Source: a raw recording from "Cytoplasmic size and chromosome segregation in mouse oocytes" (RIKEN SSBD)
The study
The authors artificially halve or double the cytoplasm of mouse oocytes, film controls alongside, and examine the acentrosomal spindle and the chromosomes in meiosis I.

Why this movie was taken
It is one of many recordings made to compare oocytes of different cytoplasmic size. Whether this oocyte is halved, doubled or a control was not recorded. Left panel: confocal fluorescence, maximum projection of 11 planes 4 µm apart. Markers are not named in the archive; green (EGFP channel) is probably spindle microtubules and magenta (mCherry channel) probably chromosomes, both inferred. Right panel: transmitted light, middle plane only. 0.119 µm per pixel, field 53 µm; 200 frames about 5.04 min apart, 0 to 1003 min. The stage at the first frame is not recorded. Whole-field jumps are probably the microscope re-centring on the chromosomes. Images are smoothed, gamma 0.8, with fixed contrast per channel, so a weak channel can show mostly background; bleaching is uncorrected. Sixteen frames are missing and black. The projection hides depth.

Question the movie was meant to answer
How do the spindle and chromosomes behave over time in this oocyte, and does that behaviour depend on cytoplasmic size?

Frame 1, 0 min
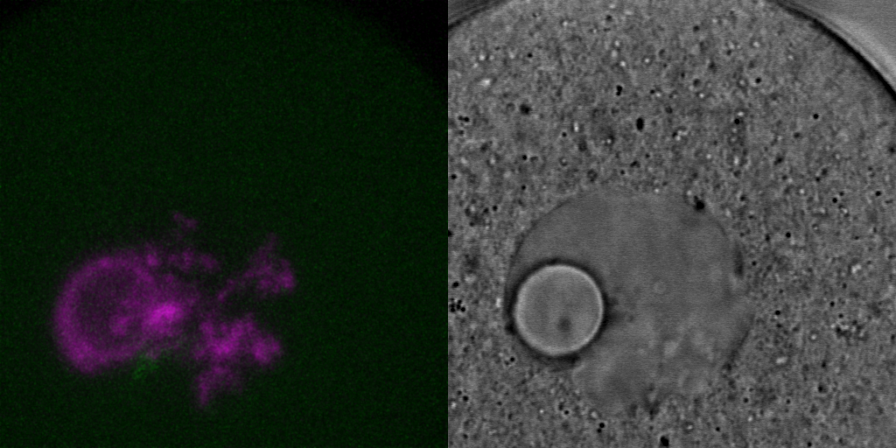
This is a fully grown mouse oocyte still in prophase I arrest, or just leaving it, because its nucleus (the germinal vesicle) is still a clear compartment about 29 µm across in granule-filled cytoplasm. Inside sits a dense, round nucleolus about 10 µm wide. The chromatin, inferred from the mCherry signal, forms a shell around the nucleolus, with strands and clumps spreading into the nucleoplasm. Such a shell is typical of transcriptionally quiet oocytes that are competent to mature.

Normally, Cdk1 activation breaks down the nuclear envelope and the chromosomes condense into 20 bivalents. Mouse oocytes lack centrioles, so microtubules grow from many acentriolar organizing centres and around chromosomes, form a ball, and sort into a bipolar spindle. The spindle aligns the bivalents, moves to the cortex, and segregates homologues into egg and polar body. The experiment asks whether cytoplasmic volume alters spindle assembly and chromosome control; this cell's size class is unknown.

No spindle exists yet. The probable microtubule marker is diffuse apart from one faint patch at the nuclear edge near the nucleolus, probably an organizing centre. The nuclear outline is uneven on that side and beyond, perhaps envelope folding or early breakdown; one frame cannot distinguish these.

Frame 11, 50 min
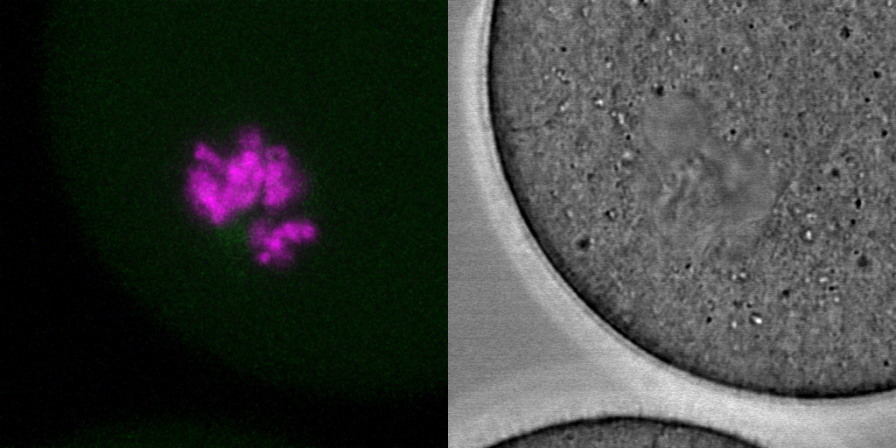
The oocyte has resumed meiosis and broken down its nucleus, probably as Cdk1 activity crossed its threshold. The nucleus kept a defined edge until 35 min, so its uneven outline at 0 min was not breakdown. The nucleolus was still large at 25 min, had shrunk at 35 min and was gone at 40 min, when the nuclear boundary had also dissolved. Only a shrinking, ragged clear zone remains, as cytoplasm and nucleoplasm mix.

The chromatin condensed alongside: its shell tightened around the shrinking nucleolus, then collapsed into bright clumps once that support vanished. The outlying group has moved closer, but individual bivalents are not resolved. Cytoplasmic actin or early microtubules could pull them together; neither is shown doing so. The probable microtubule signal is only a faint haze beside the chromosomes, so no spindle has formed.

The visible arc of the cell edge fits a circle about 73 µm across, within the 70–80 µm usual for mouse oocytes [PMC4728387]. Halving the volume would leave about 56–63 µm and doubling it would give about 88–100 µm, so the arc favours a normal size, though a partial arc cannot settle this.

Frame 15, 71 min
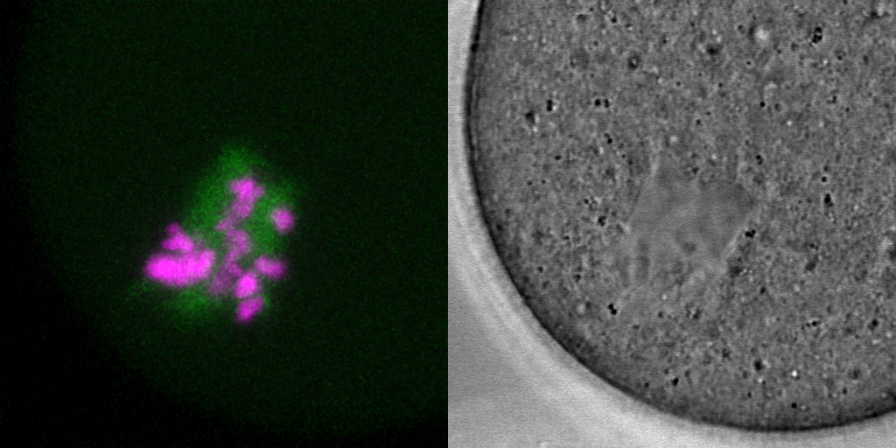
The oocyte has begun building its spindle, and its chromosomes are coming apart as the microtubules grow. By 55 min, 15 min after the nuclear boundary had gone, the probable microtubule marker formed separate patches around the chromatin. These included the site of the earlier haze, which now looks like a true nucleation site. The patches brightened and spread, and by 71 min those on one side had merged into a broad mass among the chromosomes. Assembly from several places fits multiple acentriolar organizing centres, probably helped by Ran-GTP from chromatin; neither is labelled.

The compact chromatin has opened into discrete bodies a few micrometres long, some probably single bivalents, while one dense cluster remains unresolved near the margin facing the cortex. Growing microtubules probably push and slide chromosomes apart, although continuing condensation also helps resolve them.

An angular, granule-poor area overlies the array, so organelles remain excluded. There is no bipolar axis or chromosome alignment yet.

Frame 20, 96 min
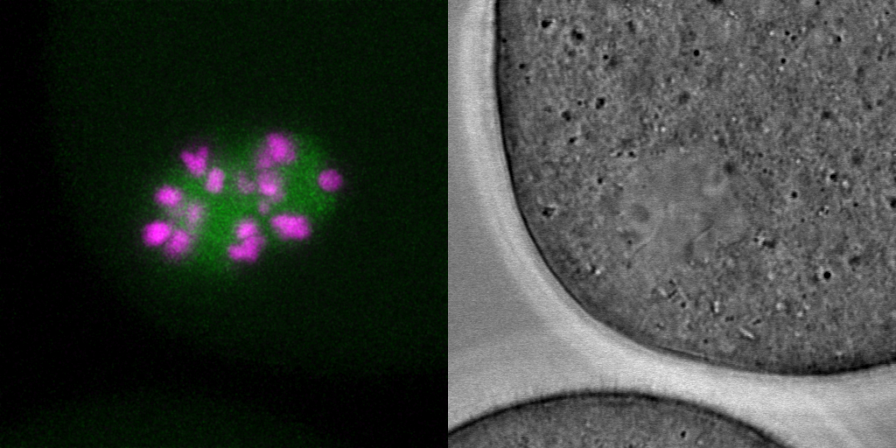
The oocyte has consolidated its microtubule patches into one ovoid mass, and the chromosomes have moved apart and outward on it. The probable microtubule marker is more even, without focused poles. The dense chromatin cluster on the cortex-facing side stayed packed until 81 min, loosened by 86 min and is now several separate bodies. Chromosomes span about 24 µm, up from about 18 µm, with many near the mass's margin and few inside it.

Growing microtubules and chromosome-borne kinesins probably slide chromosomes outward along microtubule sides. In other mouse oocytes, this individualisation leads to a ring-like prometaphase belt, and stable end-on kinetochore attachments form hours later. No belt is evident here, and the projection cannot distinguish surface from interior chromosomes. The elongation is not yet proof of bipolarity, since tilt or spread alone could produce it.

Granules remain largely excluded from the spindle region. The cell outline is now less evenly curved, weakening my earlier diameter estimate.

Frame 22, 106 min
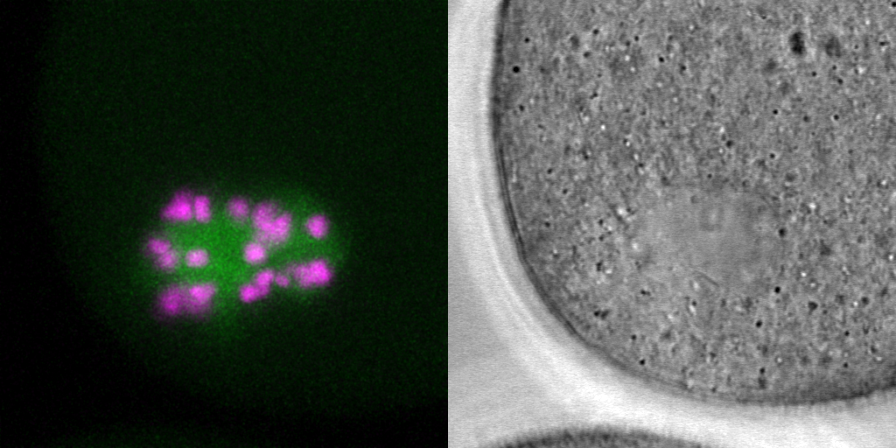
The oocyte is strengthening the centre of its microtubule mass while the chromosomes rearrange around it. The probable microtubule marker is now brighter in a chromosome-poor lane between two groups of chromosomes. Most bodies lie along the outer margin, with only a few in the projected interior. This supports outward sliding along microtubule sides, but overlap can also fake an edge or an interior position.

The chromosomes changed places without spreading further: their longest span is still about 22-24 µm. The cluster at the cortex-facing end had separated into several bodies by 101 min, although some overlap again at 106 min. The array's long axis also turned by roughly 15°, so it is still mobile or reorganising. With no focused poles or equatorial belt, bipolarity remains unproven.

The granule-poor zone now appears as a more even oval, consistent with a denser array excluding organelles, though a changed optical plane may contribute. The array's edge stays about 6 µm from the nearest cortex, so the spindle has not started to migrate.

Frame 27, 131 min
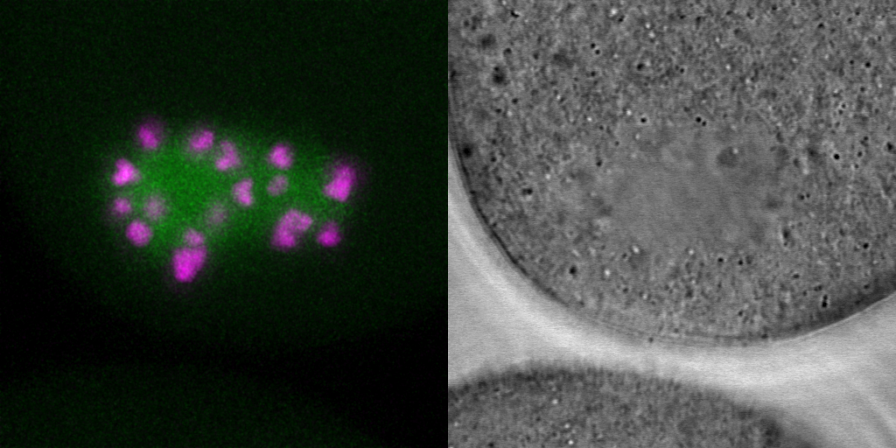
The oocyte's microtubule array has grown and pushed its chromosomes farther apart. Their longest span rises from about 22 to 29 µm, mostly by 116-121 min, then nearly levels off. The crossways spread also increases modestly, so the array is enlarging rather than simply stretching into a spindle.

The array is uneven. The former chromosome-poor lane has widened into a broad core of the probable microtubule marker, loosely ringed by chromosomes, while a smaller group sits on a weaker extension facing away from the nearest cortex. This ring could be an early prometaphase belt seen partly end-on, but chromosomes coating a ball would project similarly, and the second group does not fit a single belt. Microtubule sliding, probably by kinesin-5, plus chromosome-borne kinesins could drive the spreading.

Several chromosomes now show two lobes, consistent with individual bivalents. The granule-poor zone has enlarged, supporting real growth. No poles are focused, and the array has not clearly approached the cortex.

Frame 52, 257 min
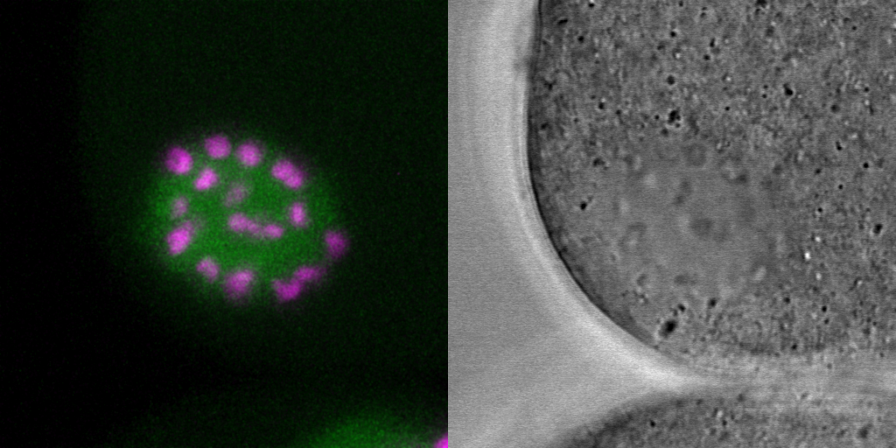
The oocyte has drawn its two chromosome groups into one compact, nearly round array, about 3.6 h after nuclear breakdown. The chromosomes first stretched slightly further, to roughly 31 µm at 151 min, then gathered to about 26 µm by 192 min and 22 µm by 217 min; since then they have mainly rearranged. The 131 min elongation was therefore not a lasting spindle axis.

Most chromosomes now circle a core of the probable microtubule marker, with a short row inside. This fits a prometaphase belt viewed along the spindle axis, which would hide both poles, but chromosomes coating a ball would project similarly. Transmitted light shows rounded profiles matching several ring and inner chromosomes, tentatively favouring a shared level. Microtubule sorting by opposing motors probably merged the groups.

About 17 separate bodies are visible, close to the expected 20 bivalents given overlap. No chromosomes are segregating. The array's edge lies about 5 µm from the nearest cortex, against about 7 µm at 131 min, so a slow approach may have begun, although a tilting array could also change this projected gap.

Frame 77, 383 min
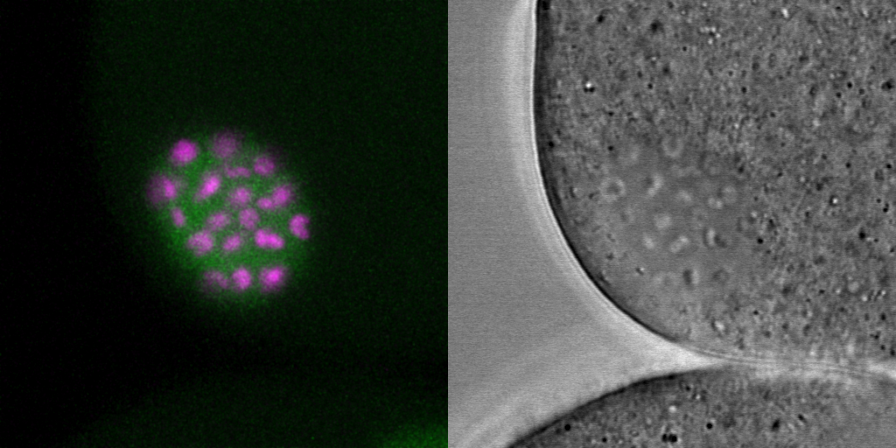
The oocyte has gathered its chromosomes into what is probably a metaphase plate seen nearly end-on, 5.7 h after nuclear breakdown. The ring and its hollow centre were filling by 277 min, and from about 343 min roughly 18-20 bodies are spread across the array, close to the expected 20 bivalents. Their span also tightened by 2-3 µm.

At 297 min the chromosomes formed a slanted band with the probable microtubule marker extending beyond both sides, and several bivalents elongated across it. This fits a bipolar spindle tilted into view, so it supports the end-on belt proposed earlier. The single transmitted-light plane now shows many chromosome profiles together, which weakens the ball-coating alternative. Later changes in outline suggest the spindle still rocks.

The filling probably reflects bivalents moving inward as kinetochores gain end-on, bi-oriented attachments, though attachments are not shown. Homologues have not separated, presumably with the checkpoint still restraining APC/C.

The spindle is also nearing the cortex. The gap at the array's edge has closed from about 5 to 3 µm since 257 min, and the chromosomes' centre has moved from about 16 to 13 µm away. This fits the migration that precedes anaphase in mouse oocytes, which in other work needs actin nucleators [PMC3128265]; actin is not labelled here, and rolling could contribute.

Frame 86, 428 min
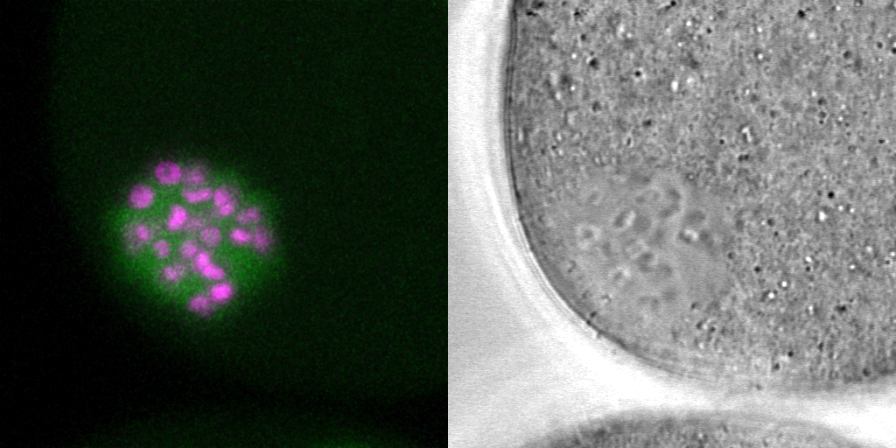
The oocyte is holding in probable metaphase I about 6.5 h after nuclear breakdown, with its spindle still turning and its homologues still joined. Between 398 and 413 min the chromosomes briefly projected as a looser oblique band, and the probable microtubule marker showed on the cortex-facing side, then at 413 min on both sides. By 423-428 min they again filled a roughly round outline about 18-19 µm across. This second glimpse of microtubules flanking the chromosomes strengthens the tilted bipolar spindle reading, although neither pole is resolved.

The tilting could come from uneven pulling or pushing by cytoplasmic actin, but the whole oocyte may have rolled: its gap to the neighbouring oocyte widened and the optical plane seems to have changed.

About 18 bodies remain visible, and a few look like small rings, as bivalents with two chiasmata can when seen face-on. Presumably cohesin still holds them. The array's edge stays about 3 µm from the nearest cortex, so its approach has slowed to almost nothing over this interval.

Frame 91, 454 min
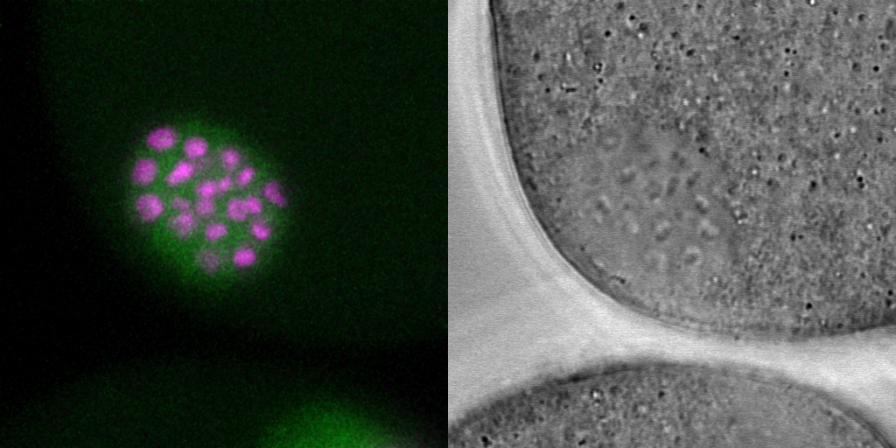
The oocyte is holding its bivalents in a steady arrangement 6.9 h after nuclear breakdown, which strengthens the reading of a metaphase I plate seen nearly end-on. From 433 min most bodies keep the same neighbours, including a bright one at the margin facing the neighbouring oocyte and a wedge-shaped one at the side away from the cortex. About 19 are now resolved, and their span stays near 18-19 µm. Earlier, chromosomes exchanged places; this order probably reflects kinetochores held between opposing microtubule bundles, although no attachments are visible.

The spindle still tilts slightly: the probable microtubule marker forms a crescent on the cortex-facing side at 438 min, flanks both sides at 444 min and favours the cortex side again at 454 min. That fits two half-spindles projecting past a plate, with the poles unresolved.

Homologues remain joined, so anaphase has not begun. The array already lies close to the cortex, with its edge a little under 3 µm away and the chromosomes about 5 µm away, and any further approach is slow. The neighbouring oocyte shows a similar concentrated marker patch, probably its own spindle.

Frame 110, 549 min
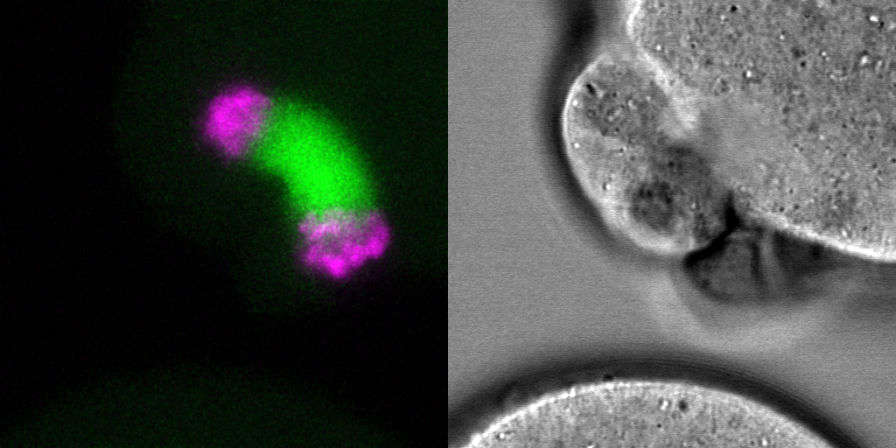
The oocyte has gone through anaphase I and is trying to divide, about 8.5 h after nuclear breakdown. By 484 min the probable microtubule marker flanked a tilted band of elongated bivalents, confirming a bipolar metaphase I spindle. The plate then tightened to about 15 µm, and the spindle settled along the cortex, about 2 µm from it by 524 min. At 529 min the chromosomes looked smaller, dimmer and slightly dispersed along the spindle, probably as homologues began to part. By 534 min they formed two sets about 13 µm apart, now about 19 µm. APC/C presumably triggered cohesin cleavage by separase. No chromosome is visibly left between the sets, where the marker concentrates in a dense, curved central spindle, though refocusing may add brightness.

The cortex was still smooth at 529 min but bulged by 534 min. It now carries a large granular lobe beside one set and a second, out-of-focus bulge over the other. In meiosis II oocytes, a spindle lying along the cortex also raises a protrusion over each set through Ran-GTP and actomyosin, then rotates [PMC8448345]; something similar is likely here. Which set enters a polar body is unsettled.

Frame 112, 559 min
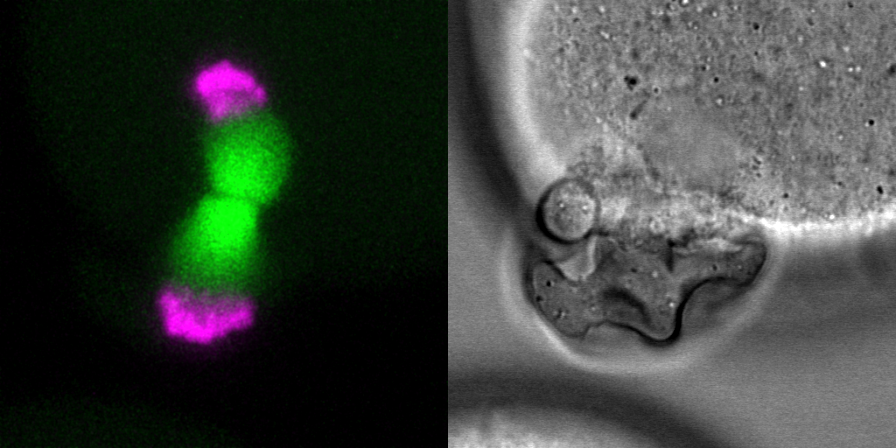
The oocyte is now completing its asymmetric division: a contractile ring is probably pinching the central spindle while one chromosome set goes into the forming first polar body. The sets moved from about 19 to 25 µm apart by 554 min and to about 27 µm now, so spindle elongation continues but is slowing. The probable microtubule marker has narrowed to a waist, from about 7 µm at 554 min to about 6 µm. A dim slit now crosses it, consistent with early midbody formation, where densely packed proteins can exclude label.

The spindle has swung by roughly 45° and now runs across the cortex, with one set in the cytoplasm and the other over a crumpled lobe. The out-of-focus bulge was therefore the forming polar body. The large granular lobe beside the retained set no longer stands out from the oocyte margin. In meiosis II, the protrusion over the retained set collapses while the spindle rotates [PMC8448345], so retraction is likely, but the optical plane shifted towards the polar body at the same time and could hide the lobe; whole-cell rolling could also add to the swing. Uneven actomyosin tension could explain the polar body's wrinkling and the small round bleb. Cytokinesis is not finished.

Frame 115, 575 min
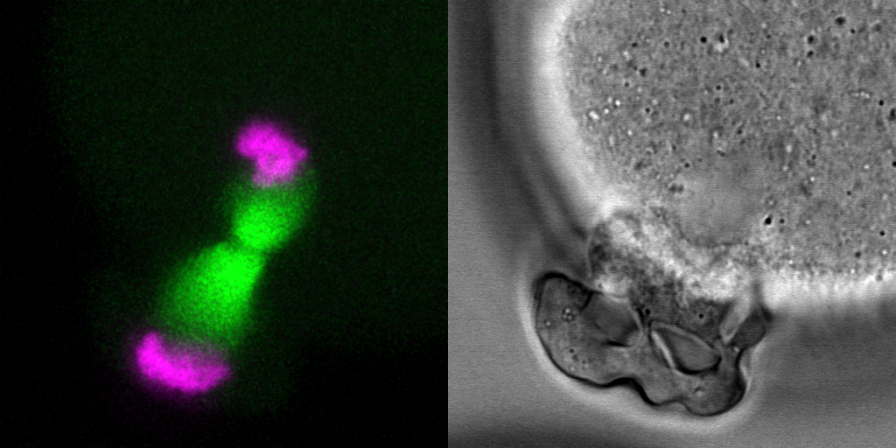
The oocyte has almost finished separating its chromosome sets and is now in slow cytokinesis, with its midzone microtubules bundled at the contractile site. The sets are 27-28 µm apart throughout, so elongation has nearly stalled. The central-spindle waist narrows to about 4 µm, with most of the change by 565 min. Its dim cross-slit persists, which strengthens the early-midbody reading, but the halves remain joined and abscission is not evident.

The oocyte-side half of the spindle shrinks and fades towards its chromosomes while the polar-body half stays broad, perhaps because its microtubules depolymerise sooner, though tilt may contribute. The axis swings another 15-20° with no chromosome left between the sets.

The forming polar body is changing shape quickly: its round bleb is no longer visible by 565 min, the lobe swells into a smooth dome by 570 min, then crumples again by 575 min. Such reversals fit pressure and uneven actomyosin tension acting on a loosely anchored membrane, although a shifting optical plane could exaggerate the folds.

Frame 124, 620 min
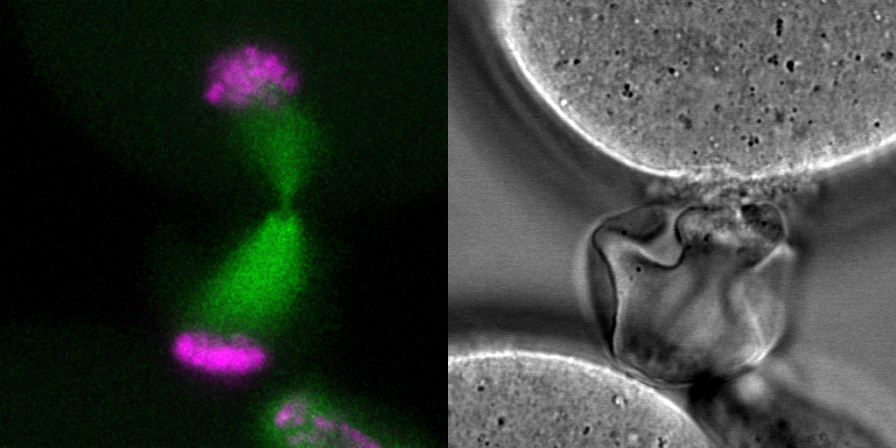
The oocyte is nearing the end of polar body formation: the contractile ring is probably squeezing the central spindle towards a midbody, while the retained chromosomes have begun to loosen. The neck narrows gradually, from about 4 µm to 3 µm by 605 min and under 2 µm now. Faint label still bridges it, so abscission is not shown.

The chromosome sets moved from about 28 to 33 µm apart, so slow elongation has resumed, although reduced tilt could contribute. The oocyte-side half-spindle thins and dims far more than the polar-body half, which supports earlier microtubule loss there.

Between 605 and 620 min the oocyte's compact chromosome mass opened into a broader cluster of small bodies, while the polar-body set stayed a dense plate. Mouse oocytes enter meiosis II without interphase, so Cdk1 is probably rising again, but no new spindle is evident. The oocyte edge is now smooth, and the polar body, still repeatedly folding, is a distinct lobe outside it.

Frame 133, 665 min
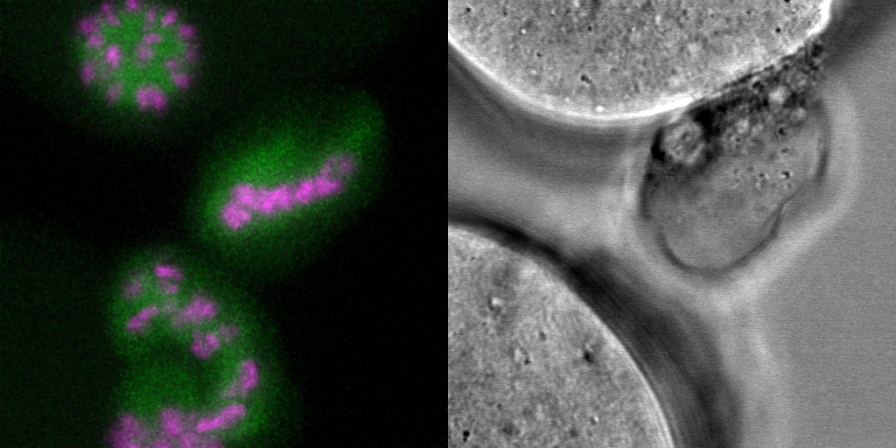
The oocyte has entered meiosis II directly, without re-forming a nucleus, and is building its second spindle 10.4 h after nuclear breakdown. Its chromosome cluster split into separate bodies by 625 min. The probable microtubule marker appeared among them by 635 min, and by 645 min formed a rounded core. Roughly 20 bodies now lie around and within an array about 14 µm across, close to the 20 sister-chromatid pairs expected. Chromosomal Ran-GTP and rising Cdk1 probably drive this assembly. No poles are resolved, so a ball and a bipolar spindle seen end-on both remain possible.

The microtubule bridge between the cells thinned at 630 min and was lost by 635 min. The chromosome sets still stayed about 32-33 µm apart until 645 min, and only then came closer, to about 24 µm, perhaps because the stiff link had gone or the cells rolled. Abscission is plausible but not shown.

The polar body's chromosomes also loosened, later and less fully, into a ragged row about 17 µm long. Its wedge-shaped half-spindle became diffuse marker on both sides, still about twice as bright on the oocyte-facing side, suggesting a decaying half-spindle rather than a new one. Its surface folds have largely smoothed out, as if cortical tension had eased.

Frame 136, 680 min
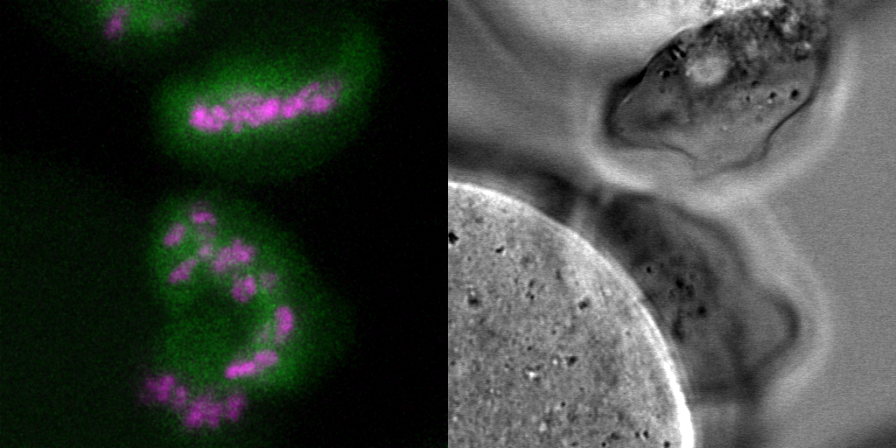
The polar body is still changing shape while the chromosomes inside it form a straighter, more even row. Its ragged line of bodies tightens by 675 min, lengthens slightly to about 18 µm and swings by about 10°. The probable microtubule marker is still brighter on the oocyte-facing flank, where the old half-spindle lay, but that excess is fading. Microtubules may be drawing these chromosomes into a plate under the same meiosis II conditions as the oocyte, but no poles are visible, and turning of the lobe could also tidy the projected row.

Tension in the polar body's cortex had not lastingly eased, as I suggested at 665 min: its dome pulls into a pointed corner by 675 min and is creased again at 680 min.

The oocyte's array kept its radial arrangement through 675 min, then mostly left the field on re-centring, so its meiosis II progress cannot be followed here.

The neighbouring oocyte has probably divided too. A granular lobe holds chromosomes scattered in an arc, and a separate cluster beside a rounded marker patch overlies that oocyte's margin, perhaps its own meiosis II spindle.

